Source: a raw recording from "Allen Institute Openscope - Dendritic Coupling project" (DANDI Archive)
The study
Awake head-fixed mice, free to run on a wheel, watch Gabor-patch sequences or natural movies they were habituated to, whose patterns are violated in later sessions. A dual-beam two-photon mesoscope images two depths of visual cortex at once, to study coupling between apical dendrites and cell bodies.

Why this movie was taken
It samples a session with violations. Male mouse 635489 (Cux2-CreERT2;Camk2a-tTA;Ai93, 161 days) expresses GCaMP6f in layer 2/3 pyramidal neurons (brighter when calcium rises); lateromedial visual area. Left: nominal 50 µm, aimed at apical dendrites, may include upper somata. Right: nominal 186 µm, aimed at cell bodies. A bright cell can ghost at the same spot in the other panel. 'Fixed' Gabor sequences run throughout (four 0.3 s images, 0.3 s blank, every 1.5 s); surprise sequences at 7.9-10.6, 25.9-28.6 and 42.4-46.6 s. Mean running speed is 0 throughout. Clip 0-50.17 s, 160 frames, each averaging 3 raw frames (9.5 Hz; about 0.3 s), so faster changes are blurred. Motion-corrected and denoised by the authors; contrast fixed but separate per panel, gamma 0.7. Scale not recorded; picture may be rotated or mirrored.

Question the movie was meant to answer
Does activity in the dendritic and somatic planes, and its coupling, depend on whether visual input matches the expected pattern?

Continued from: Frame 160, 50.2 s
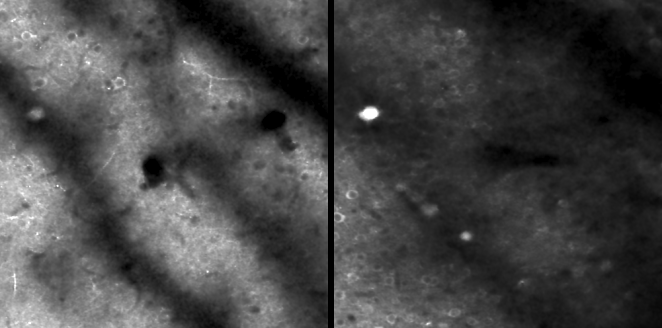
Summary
Layer 2/3 pyramidal neurons receive much of their feedforward and local input near the soma and much long-range feedback on apical tufts. GCaMP6f reports calcium that enters with spikes and dendritic depolarization. Most neurons stayed quiet, and deep somata took turns with brief transients. Small groups fired together around 4.4, 28, 29.5 and 37.7 s, and neuropil at both depths brightened by a few percent near 4.4, 10.7, 27.8 and 37.9 s.

Three filled deep somata burst. The upper one fired near 7.3, 10.4, 19.9, 39.8, 41.3, 43.9 and 49.2 s, and weakly at 33.1 s; the lower near 36.3-37.2 and 44.2 s, and weakly at 10.4 s; the middle only at 39 s. Neurites dimmed within about a second; the upper and lower somata took several.

A superficial neuron fired at 4.1 s and another upper-layer neuron twice, around 26.5 and 27.8 s. Shallow dendrites flared at 32.5 s, 36.3-37.5 s and most widely at 43.9-44.2 s.

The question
The surprise part is not answered. Onsets of deep activity were not detectably more frequent around surprise sequences, and filled somata burst in both contexts. The best candidates are the upper-layer soma's second rise at 27.5 s and the dendritic event at 43.9 s. Each came about 0.6 s after the first unexpected image if, as in earlier recordings with this design, only the fourth image is replaced (PMC10192216). The first surprise recruited only a weak neuropil rise.

On coupling, three deep cells each had a shallow partner. A small point lit with every burst of the upper cell (correlation of rises 0.94). A set of branches followed the lower cell in steps at 36.3, 37.2 and 44.2 s (0.88). A spot followed a ring-shaped soma near 1.9, 24.5, 42.5 and 48.5 s, but not each time it fired. None lay opposite its soma, so these are not ghosts. The pairs of the filled cells reappeared at the same places in other recordings of this mouse: the upper cell's point on two other days, the lower cell's branches on one. Coupling is therefore probable in these cells, in both contexts; whether surprise changes it needs many aligned repeats.

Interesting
1. Filled somata burst strongly and recover slowly. They could be sensor-overloaded yet excitable, or healthy cells with high calcium. Epileptiform events were found in 1 of 7 mice of this Cux2 cross (PMC5604087); only weak neuropil rises lasting about a second appeared here, which is not that pattern, though 0.3 s frames could hide it. Confidence is high in the bursting, low in its cause. Nuclear-to-cytoplasmic sensor ratios, histology and targeted recordings would test it.

2. The widespread event at 43.9 s combined branches that follow the lower cell with others that were dark at 36.6 s and led by one frame. Either the lower cell's tuft is recruited more fully at times, or a neuron whose soma is out of view joined in. In layer 5 cells of primary visual cortex, almost all tuft events reach the soma, while about 40% of somatic events fade before the tuft, regardless of visual stimulation (PMC6974354); the ring-shaped soma's partial pairing would fit that. Confidence is fairly high in the pairing, low in the cause of the extra branches. Tracing through a z-stack, then faster imaging, would separate these.

3. Small deep groups co-activated with neuropil while the mouse was still. They could be assemblies driven by images or by arousal. The number of cells active together did not exceed chance when their traces were shifted in time, so the shared neuropil rise is the stronger evidence of common drive. Image-phase alignment and pupil tracking would test it.

